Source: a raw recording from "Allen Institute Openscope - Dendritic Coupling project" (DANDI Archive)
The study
Awake head-fixed mice, free to run on a wheel, viewed Gabor-patch sequences and natural movies whose patterns were violated in later sessions. The collection was made to ask whether coupling between apical dendrites and somata depends on how well visual input matches predictions.

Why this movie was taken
It is one recording of many, an excerpt not chosen for its content, from a session with regular sequences only. Male mouse 634402 (Cux2-CreERT2;Camk2a-tTA;Ai93, 105 days old), anteromedial visual area. Layer 2/3 pyramidal neurons express GCaMP6f; brightening reports calcium rises with activity. Two planes were recorded simultaneously: left, nominal 50 µm, aimed at apical dendrites (may include upper somata); right, nominal 181 µm, aimed at cell bodies. A bright cell can ghost at the same spot in the other panel. Blank screen 0 to 9.9 s; then Gabor sequences to 42.6 s (four 0.3 s images, 0.3 s blank, every 1.5 s). Recorded running speed is 0 throughout. Recorded at 11.2 Hz, three raw frames averaged per frame (about 0.27 s), so single images are barely resolved. Motion-corrected and denoised by the authors; contrast fixed separately per panel; scale not recorded; view may be rotated or mirrored.

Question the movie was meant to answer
How does calcium signal in each plane behave during blank screen and regular Gabor sequences, and how do the two planes relate?

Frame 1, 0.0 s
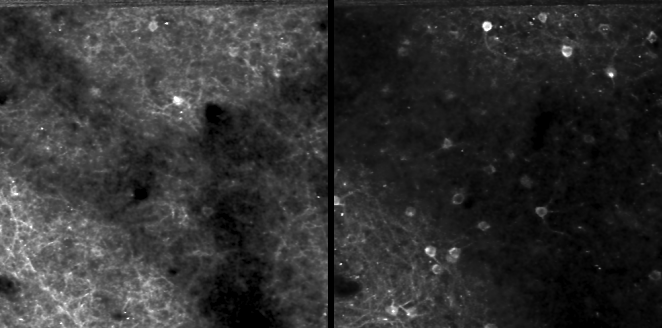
Layer 2/3 pyramidal neurons in the anteromedial visual area combine two streams of input. Their basal dendrites and somata take mostly feedforward and local drive, while their apical tufts near the pia receive much of the feedback from higher areas, thought to carry predictions. In other work, somatic spikes can backpropagate into the tuft, and dendritic spikes can push the soma to fire. GCaMP6f reports the resulting calcium in both compartments. Here the mouse sits still before a blank screen; regular Gabor sequences will then show whether tuft and soma signals rise together.

The superficial plane holds a dense felt of fine processes, probably mostly apical dendrites, crossed by dim bands and round voids that fit blood vessels blocking light or excluding labelled tissue. Its brightest soma, with dendrites of its own, has no deeper match and is probably a genuine upper neuron. In the deeper plane, scattered somata appear as rings because GCaMP stays largely out of the nucleus. A few are much brighter, even filled, which could mean recent firing, high expression or display saturation; one frame cannot tell. The deeper plane also cuts a mesh of processes in one corner, so it is not purely somatic. At least three fainter superficial rings match deeper somata and are probably ghosts, so their shared signal would not show coupling.

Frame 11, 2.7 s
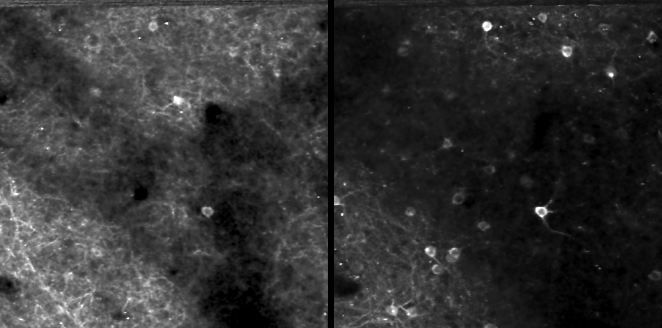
One layer 2/3 pyramidal neuron in the deeper plane fires spontaneously while the screen is blank and the mouse sits still. Its GCaMP6f signal stays low until about 1.3 s, climbs steeply from 1.6 s to a first peak at 2.1 s, falls back by about a third at 2.4 s and rises again by 2.7 s. The indicator decays within a few hundred milliseconds after brief firing, so the two rises probably reflect separate spike bursts in quick succession. The bright ring around a darker nucleus shows a healthy cell whose rise is calcium, not filling.

Its proximal dendrites and one long, thin process light up with it. Spikes backpropagating from the soma would explain this, though the sampling is too slow to show which compartment led. A matching ring brightens at the same spot in the superficial plane, at roughly a fifth of the strength, which is probably a ghost, not coupled tuft activity. Most neighbouring somata and the superficial felt change little, so this looks like sparse, single-cell activity, perhaps internally driven, without a network-wide event.

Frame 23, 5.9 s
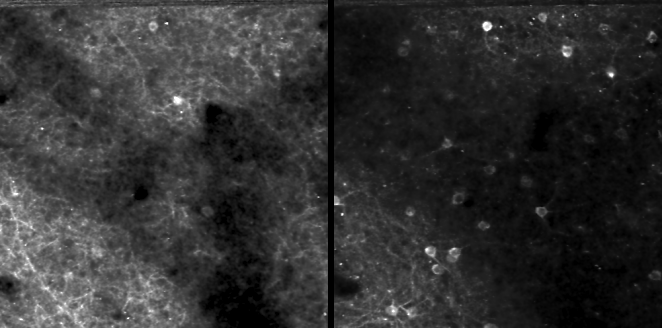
The spontaneously active layer 2/3 neuron fires harder, then falls silent, while other deeper cells take turns under the blank screen. Its GCaMP6f signal is highest at 2.9 to 3.2 s, where the display saturates and hides the nucleus; its unsaturated superficial ghost peaks at 2.9 s. Another spike burst probably added calcium before the last had cleared. The soma dims steeply by 4.3 s and is near its resting level by 4.8 s, as expected when spiking stops and pumps and buffers clear calcium. Its dendrites and ghost fade in step.

A second deeper soma, within the mesh of processes, rises at 3.2 s and peaks at 3.5 s, with neurites beside it strongest at 3.7 s. They may be its dendrites or belong to another cell. From 3.5 to 4.3 s a string of puncta also brightens along a long arc across the deeper plane. Their shared timing and alignment fit boutons of one axon, and their late start argues against the first neuron as its source. A third soma, in the bright cluster, rises at 5.4 to 5.6 s. Activity stays sparse, but it is not confined to one cell.

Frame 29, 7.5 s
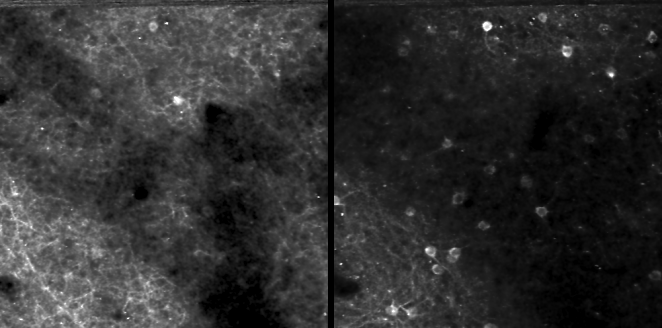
A short stretch of dendrite at the field's edge in the superficial plane has a brief calcium transient, and deeper neurons fire moments later. The dendrite's GCaMP6f signal peaks at 6.7 s and has largely gone by 7.0 s. Calcium probably entered during one short event rather than sustained firing. A small spot at the deeper plane's edge brightens at the same time, but at a displaced position, so neither looks like a ghost of the other.

The dendritic event could be a local dendritic spike or clustered synaptic input. It could equally be spikes backpropagating from a soma at or beyond the edge, since its parent cell cannot be identified.

In the deeper plane, a bright soma and a dim, isolated one both brighten at 7.0 s and are near baseline again by 7.2 to 7.5 s, fitting brief spiking. A punctum lights up at 7.0 to 7.2 s. The somata peak one sample after the dendrite, lie away from it and did not share its timing exactly, so no link can be claimed. With the screen still blank, spontaneous activity remains sparse.

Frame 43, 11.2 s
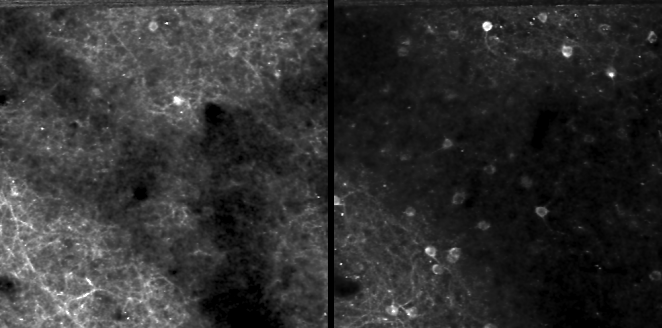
A branching dendrite in the superficial plane becomes active just after the Gabor sequences begin. Its GCaMP6f signal is low through 9.9 s, begins to climb at about 10.2 s, peaks at 10.4 s, roughly 0.5 s after the first image, and remains high at 11.2 s. Signal this prolonged suggests repeated or sustained calcium entry, unlike the brief edge-dendrite transient earlier. Several arms around one branch point brighten together, so the event spans more than a single spine. By 11.2 s the arms outshine the junction, perhaps because calcium clears or enters unevenly along the branch.

The new visual input could be driving it, since the steep rise follows stimulus onset, but a single coincidence leaves a spontaneous event possible; repeats at later sequences would help decide. No matching structure brightens in the deeper plane, even faintly, arguing against a ghost. The sampled somata show no clear rise, but the parent soma is unidentified, so a dendritic spike and backpropagating spikes both remain possible. Most other processes barely change, so stimulus onset brings no obvious population-wide response.

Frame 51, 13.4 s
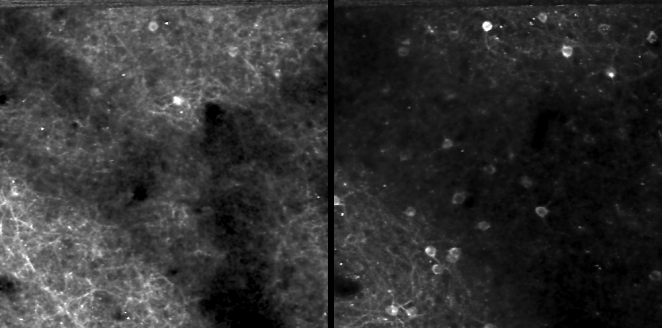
The active branching dendrite in the superficial plane stops drawing in calcium and recovers. Its GCaMP6f signal, strong at 11.2 s, drops sharply by 11.5 s, then more slowly through 12.0 s, and only the dim outline of its arms remains by about 12.3 s. The arms around the branch point dim together, fitting the end of one shared event while pumps and buffers clear calcium and the indicator unbinds it.

By the stated schedule, new Gabor sequences began near 11.4 and 12.9 s, yet the branch faded through the first and had not brightened again by 13.4 s. This weakens the idea that each sequence drives it. A spontaneous event now seems more likely, although a response to the first onset that then adapted, or an unreliable one, remains possible.

The deeper somata and most of the superficial felt stay near their earlier levels, so these sequences recruit no obvious widespread activity, and no soma–dendrite pairing can be tested here.

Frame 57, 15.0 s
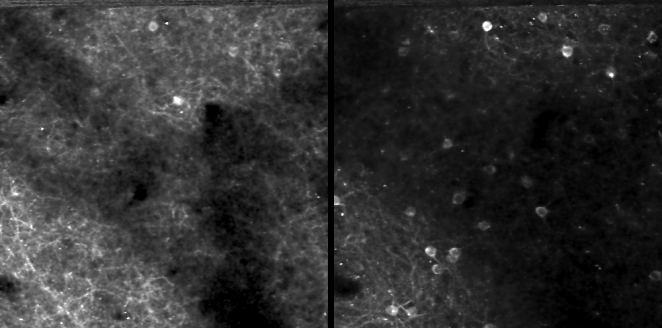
Both layers stay mostly quiet around another Gabor sequence, due near 14.4 s, but one arm of the previously active superficial branch has a calcium event on its own. It brightens at 14.2 s, just before that onset, and has mostly faded one sample later. The rest of the branch stays dim. Calcium confined to one arm fits clustered synaptic input or a local dendritic spike better than spikes sweeping through the whole branch, though weak backpropagation into one arm is possible. The branch as a whole has now missed several onsets, which further weakens a reliable sequence-locked drive.

In the deeper plane, the small edge spot brightens at 14.2 to 14.5 s, without the superficial edge dendrite that rose with it earlier. The two are therefore not locked together. A punctum among the processes near the brightest deeper soma stands out at 14.5 to 14.7 s and weakens by 15.0 s. No sampled soma shows a clear, sustained rise, so the source cells remain unknown. The superficial felt looks slightly dimmer at 15.0 s, but vessel shadows change shape in both planes, so slight tissue movement is likelier than a shared drop in activity.

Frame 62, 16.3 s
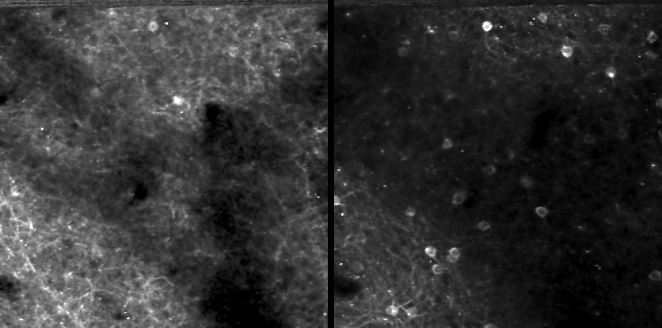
One deeper layer 2/3 neuron among the mesh of processes, the same cell that rose at 3.5 s, fires again. Its soma is brighter at 15.5 and 15.8 s, then falls back by 16.1 s, fitting a short spike burst. The neurites that brightened beside it earlier stay dark, so most of them probably belong to another cell. By schedule, the rise begins before the sequence onset near 15.9 s, late in the preceding sequence. That onset therefore cannot have triggered it, but a late-sequence response or spontaneous firing remains possible. Nearby somata change little, so the activity is not shared across the cluster.

In the superficial plane, the edge dendrite that had a brief event at 6.7 s brightens again at 16.3 s, with thin dendrites beyond the large vessel shadow. The spot at the deeper plane's edge rises with them, again displaced from the superficial dendrite, so this is not a ghost. They could share one source at or beyond the edge. The rise follows sequence onset, but the whole superficial plane also brightens slightly at 16.3 s, so tissue movement may contribute. Most other somata stay steady.

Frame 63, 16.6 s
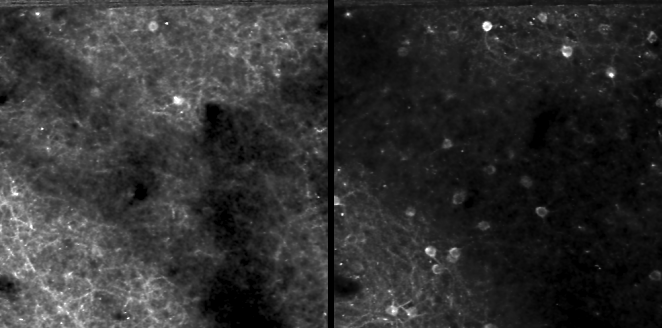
The superficial edge dendrite begins to clear its calcium, about 0.7 s after the scheduled sequence onset. Its GCaMP6f signal has dropped by roughly a quarter at 16.6 s, and the thin dendrites beyond the large vessel shadow are still visible without climbing. In the dense superficial felt on the other side, the brightest branches keep almost the same level or dim very slightly. This fits a steady baseline set by dye content and dendrite density rather than a new event.

The spot at the deeper plane's edge stays bright as the superficial dendrite fades, so the two do not follow each other exactly. The deeper somata, including the cell that fired at 15.5 s, stay near their recent levels. Small puncta near one corner of each plane stand out more, with a strong rise in the deeper one, but their positions do not match. They are probably brief calcium rises in separate small processes. No sampled soma rises with the superficial dendrites, so their coupling remains untested.

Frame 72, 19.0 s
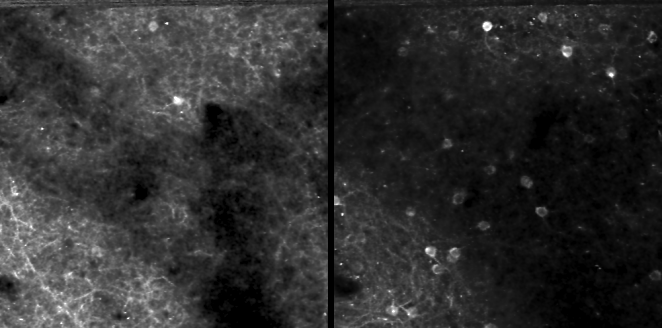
The branching dendrite that was active at 10.4 to 11.2 s has a shorter calcium event. Several of its arms brighten together at 17.1 s, drop sharply by 17.4 s and are near their earlier level by 17.7 s. This fits one brief calcium entry shared across the branch, either a dendritic spike or backpropagation from an unidentified soma, rather than input to a single spine. No matching branch or ghost flares in the deeper plane. The event comes at the end of one Gabor sequence, before the onset scheduled for 17.4 s, and follows a different phase from the first, so spontaneous activity or an unreliable late response both fit. The thin dendrites beyond the large vessel shadow have faded, so their calcium was already clearing.

In the deeper plane, some puncta of the long arc seen near 3.7 s light up again from 17.1 to 17.9 s, as repeated firing in one axon would do. Two somata follow. The bright neuron that fired at 7.0 s brightens at 18.5 s and falls by 18.7 s. The dim, isolated one starts to rise at about 18.7 s and is still climbing at 19.0 s, probably from new spiking. Both begin before the 18.9 s onset, so it may not be their trigger. No clear superficial partner brightens with either.

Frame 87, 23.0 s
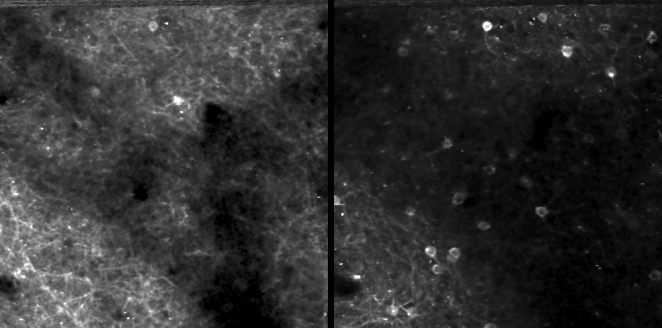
Activity in layer 2/3 stays brief and local through three Gabor sequences. The isolated deeper soma peaks at 19.3 s, is already dim by 19.8 s and stays dim through the onsets near 20.4 and 21.9 s. This fits a short spike burst whose calcium was cleared, not a response to every sequence. A short neurite in the deeper mesh also flares at 19.3 s and fades.

In the superficial plane, parts of the same branching dendrite that rose at 10.4 and 17.1 s brighten again at about 20.1 to 20.3 s and return to baseline by 20.9 s. Calcium entry began before the 20.4 s onset, so that onset did not trigger it; spontaneous activity or a late-sequence response both fit.

At 22.8 s, about 0.9 s after an onset, a small beaded cluster in the superficial felt brightens abruptly and is still bright at 23.0 s. A compact spot lights up at nearly the same position in the deeper plane, beside the vessel void, with a stronger rise. Superficial dendrites as bright as these beads have left no ghost below, so the deeper spot is probably a real signal. Some of its light could leak into the beads, but one process crossing both planes is as likely.

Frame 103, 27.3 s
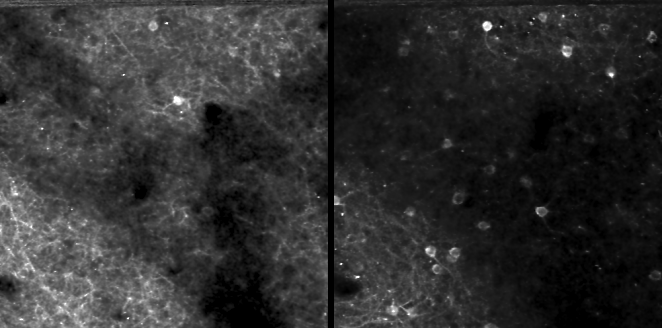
The beaded cluster clears its calcium, and neurites in the deeper mesh then fire without it. The superficial beads and the matching deeper spot are both near baseline by 23.8 s, which fits one brief event ending. At 24.6 to 24.9 s, neurites near the lowest bright somata brighten, resembling those that flared at 3.7 s. The soma beside them stays quiet, so they probably belong to another cell. Their rise begins before the onset near 24.9 s, so that onset did not start it.

At 27.3 s the deeper spot brightens again while the superficial beads remain dark. A ghost of the beads could not do this, so the deeper spot is probably a real process. It may fire without engaging the beads.

The deeper soma near the centre, with a thin process leaving it, creeps up from about 23.3 s and reaches a small peak at 27.3 s, perhaps from modest spiking. A faint ring at the same superficial position is probably its ghost. The other somata and most of the felt stay steady through the onsets near 23.4, 24.9 and 26.4 s, so regular sequences still recruit no obvious population response.

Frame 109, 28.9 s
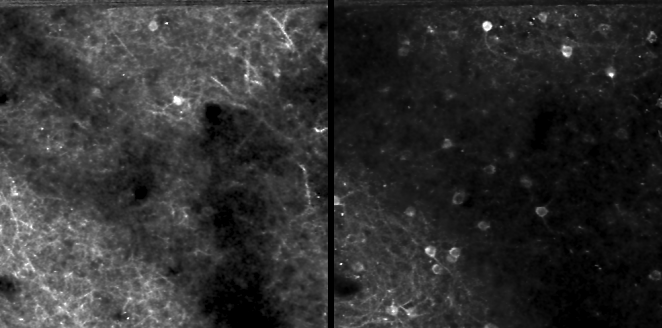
Dendrites spread across one side of the superficial plane take up calcium together, the most widespread event so far. Their GCaMP6f signal begins rising by 28.6 s and climbs strongly by 28.9 s, in separate branches near the vessel void, toward the field edge and beyond the large vessel shadow. The edge branch is the one that rose at 6.7 and 16.3 s. Such synchrony over scattered branches is easiest to explain as one neuron's tuft crossing the plane, filled by backpropagating spikes or a large dendritic spike; co-active neurons remain possible. The spot at the deeper plane's edge brightens with them, at a different position from the superficial branch, so it is not a ghost. It could be part of the same cell, but the edge cuts it off. A deeper soma across the field also starts to rise at 28.9 s. The dendritic rise comes about 0.7 to 1 s after the 27.9 s onset, but one occurrence does not establish a visual response.

Earlier, the beaded cluster flares again. Having started in the deeper spot at 27.3 s, the signal appears in the beads at 27.6 s, peaks in both planes at 27.8 s and falls by 28.4 s. Neurites in the deeper mesh light at 27.6 to 27.8 s. Both began before that onset, so it did not trigger them.

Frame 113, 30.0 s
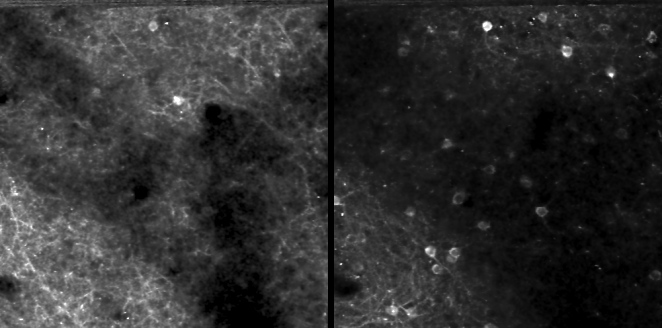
The dendrites that took up calcium together now recover together. In the superficial plane, the scattered branches are brightest at 28.9 s, only slightly dimmer at 29.2 s, and drop sharply by 29.4 s. Their shared fall fits one short event ending, with GCaMP6f releasing calcium as pumps and buffers clear it. It supports a single tuft, but neurons that fired together would fade the same way. The long diagonal branch of the group keeps a faint outline at 30.0 s, at about a sixth of its peak, perhaps from slow calcium clearance or a small shift in focus.

A dim deeper soma beside the vessel void, across the field from these dendrites, fires with them. It rises at 28.9 s, peaks at 29.2 s and is fading by 29.4 s. The overlap is suggestive, but the cell lies far from the dendrites and peaks slightly later, so it could simply be active at the same time. A second structure near the deeper plane's edge brightens weakly at 29.2 to 29.7 s, after the dendrites.

The 29.4 s onset does not reignite the larger group, so it may have been spontaneous or an unreliable visual response. The parent cell, and hence coupling, remains unresolved.

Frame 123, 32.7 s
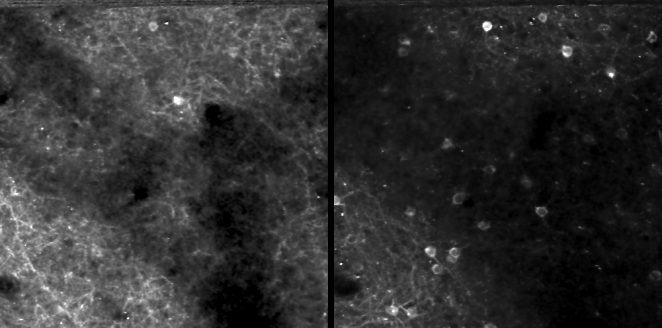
Layer 2/3 activity returns to its sparse baseline, and neither Gabor sequence starting in this interval, scheduled near 30.9 and 32.4 s, brings back the widespread dendritic event. In the superficial plane, the diagonal branch of that group is still faintly visible at 30.5 and 31.1 s, then sinks into the felt by about 32.1 s. It outlasts its neighbours, which fits slow residual calcium in a thicker or better-focused branch; slight movement could contribute. The dense felt on the opposite side keeps the same bright branches throughout. Their steadiness suggests they stand out mainly through expression and dendrite density, not ongoing spiking.

The main deeper somata also hold their levels, with no clear sustained rise after either onset. One small structure beside a dim deeper soma brightens at 32.4 to 32.7 s, too close to the onset to assign a cause. Brief or weak responses could be missed at this sampling, but the large dendritic event now looks less like a reliable sequence-locked response. With no soma and dendrite newly active together, this stretch cannot test coupling.

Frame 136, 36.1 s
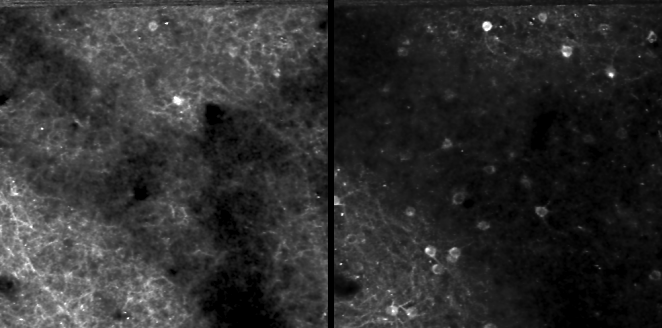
The beaded cluster takes in calcium again, its third clear flare after 22.8 and 27.8 s. The beads are near baseline at 32.7 s, bright at 32.9 to 33.2 s, down to about a third by 33.7 s and near baseline soon after 34 s. The same beads lighting together suggests one excitable process, perhaps a varicose axon or dendrite. Its peaks fall about 0.9, 1.4 and 0.8 s after sequence onsets and skip most sequences, so it is probably not tightly stimulus-locked. The deeper spot flares too, and since it also rose alone at 27.3 s, a process crossing both planes fits better than a ghost of the beads.

Neurites in the deeper mesh flare at 33.7 s and are nearly gone at 34.0 s. They match those at 24.9 and 27.8 s, again with no rise in the soma beside them, so their parent is elsewhere. The rise precedes the 33.9 s onset.

At 34.8 to 35.1 s, several superficial branches of the 28.9 s group brighten again, more weakly, about 1 s after that onset. A structure near the deeper plane's edge brightens strongly with them, at a different position. It may belong to the same cell, but slight tissue movement at 34.8 s complicates this pairing.

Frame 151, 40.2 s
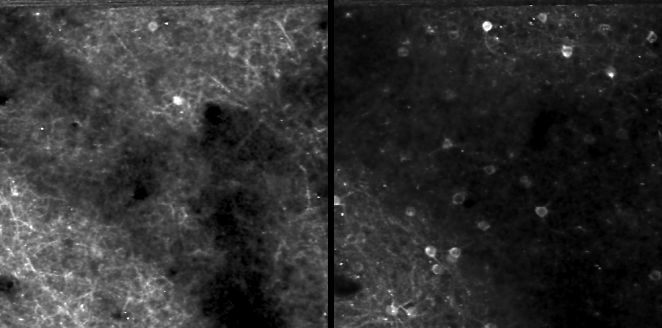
Scattered superficial dendrites start to take up calcium together again at 40.2 s. GCaMP6f has brightened in the long diagonal branch, branches beside the vessel void and toward the field edge, and a thin process beyond the large vessel shadow. Their arrangement matches the group active at 28.9 s, so one neuron's tuft may have been re-engaged by backpropagating spikes or a large dendritic spike; co-active neurons remain possible. The rise is first seen about 0.3 s after the onset scheduled for 39.9 s, and none of these branches was clearly above baseline just before.

In the deeper plane, one soma of the bright cluster fires at 38.3 to 38.5 s, the same cell that rose at 5.6 s. The spot beside the vessel void flares at 38.3 s too, but this time the superficial beads barely respond. If one process links them, calcium stayed mostly in its deeper part; if not, two neighbours simply often fire together. The central soma brightens at 39.6 s and has dimmed by 39.9 s, fitting brief spiking before the onset. Its earlier fall makes it an unlikely source for the dendrites, although the timing is coarse. The parent cell, and therefore coupling, remains unidentified.

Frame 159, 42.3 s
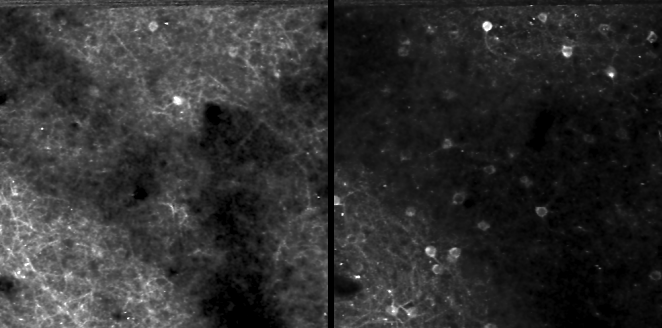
Scattered superficial dendrites complete a strong, shared calcium event, then recover. At 40.4 s, GCaMP6f brightens sharply in the long diagonal branch, branches beside the vessel void, others toward the field edge, and segments within and beyond the large vessel shadow. All have dropped steeply by 41.0 s, so entry was brief. The pattern is nearly the one seen at 28.9 s, and the same segments rise and fall together each time, which strengthens the case for one recurring tuft, though neurons that reliably fire together remain possible. The event peaks about 0.5 s after the 39.9 s onset, but the 41.4 s onset does not reignite it, so any visual response is unreliable.

No complete deeper soma rises with it, and the dendrites leave almost no trace below, so their signal is not a ghost. The spot at the deeper plane's edge brightens weakly at 40.4 s, as it did at 28.9 s. It is a candidate for part of the parent cell, which would lie mostly beyond the field, but coupling is not shown.

At 42.0 to 42.3 s the deeper spot beside the vessel void and the superficial beads flare again, less strongly than before, about 4 s after the deeper spot's last event.

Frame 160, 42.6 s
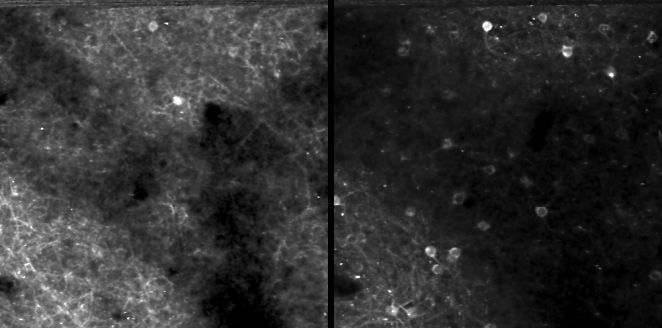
Layer 2/3 is close to its sparse baseline as the recording ends, about 1.2 s into the last Gabor sequence. From 42.3 to 42.6 s the beaded cluster and the deeper spot are both fading, so calcium is already clearing from their latest flare. The other superficial branches keep nearly the same GCaMP6f level, and the deeper somata hold theirs. The last sequence therefore ends without another large dendritic event, though a response to its end would come too late to see.

Across the movie, calcium rose briefly in single somata, short neurites and groups of dendrites, during both blank screen and sequences. None was reliably locked to sequence onset by eye, which does not exclude weak responses. The planes mostly acted separately. The ring over the central soma was probably a ghost, but the deeper spot below the beads sometimes fired alone, so that pair is not a simple one. Coupling is neither shown nor ruled out. The best candidates are a deeper spot cut off by the field's edge, which often rose with the recurring dendrites, and the process beneath the beads; neither could be traced.

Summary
Layer 2/3 pyramidal neurons receive mostly feedforward and local input near the soma and much feedback on their apical tufts. GCaMP6f reports calcium from spikes, backpropagation or local dendritic events. Here activity was sparse and brief in a stationary mouse.

During the blank screen, one deeper neuron fired with its proximal dendrites from about 1.6 s, peaked near 3 s and recovered by 4.8 s. Other deeper somata fired at 3.5, 5.6 and 7.0 s. A superficial edge dendrite had its own transient at 6.7 s.

During sequences, one branching superficial dendrite was active at 10.4 to 11.2 s and again at 17.1 and 20.1 to 20.3 s, with one arm alone at 14.2 s. Deeper somata fired near 15.5, 18.5, 19.3, 29.2, 38.5 and 39.6 s. A beaded cluster flared at 22.8, 27.8, 33.2 and, weakly, 42.3 s. Scattered superficial dendrites took up calcium together at 28.9 and 40.4 s, and more weakly at 34.8 to 35.1 s. Most somata and the dense felt stayed steady.

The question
The movie answers this partly. Both planes showed sparse transients during blank screen (1.6 to 7.2 s) and Gabor sequences (deeper somata, 15.5 to 39.6 s; superficial dendrites, 10.4 to 40.4 s). By eye, none followed every onset, and no population-wide response appeared. The large dendritic events peaked roughly 0.5 to 1 s after an onset but skipped most sequences. Weak, image-specific or display-saturated responses could be missed; in this mouse line even close-up imaging caught only about 40% of single spikes at a strict threshold (PMC8060029).

The planes mostly changed separately. Ghosting ran mainly from deep to superficial: the ring at 1.6 to 4.8 s is probably a ghost, whereas bright superficial dendrites left almost no trace below. The beads and the deeper spot beneath them are therefore probably both real, and the spot sometimes fired without the beads (27.3 and 38.3 s). A spot at the deeper plane's edge often rose with the recurring dendrites, notably at 28.9 s, but not always. No superficial dendrite was traced to a deeper soma, so coupling is not established, and any effect of violated predictions is untested.

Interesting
1. The same scattered superficial segments brightened together at 28.9 and 40.4 s, partly at 34.8 to 35.1 s, and again in a recording of this field the next day. I am confident that the group recurs, and moderately that it is one tuft; tufts of layer 5 cells also show widespread, correlated events (PMC6974354). The deeper edge spot rose with them on both days, but also alone at 14.2 s. A wider field and a z-stack could show whether it is their parent cell.

2. From 22.8 s, the deeper spot beneath the beads flared five times, 4 to 5.4 s apart, and the beads joined four times. It may be one dendrite or axon crossing both planes, with calcium failing to reach the beads at 38.3 s, or two neighbours. Recurrence is fairly certain; identity and rhythm are not. Longer records, demixing the planes and high-resolution reconstruction would help.

3. One deeper soma looked bright and filled in every frame shown, from 0.0 to 42.6 s, whereas most others were rings. Its core is saturated on display throughout. Nuclear GCaMP in a heavily expressing, perhaps unhealthy cell could explain this, as could tonic firing. Confidence in the cause is low. Unsaturated raw traces, a z-stack and targeted electrical recording would distinguish them.

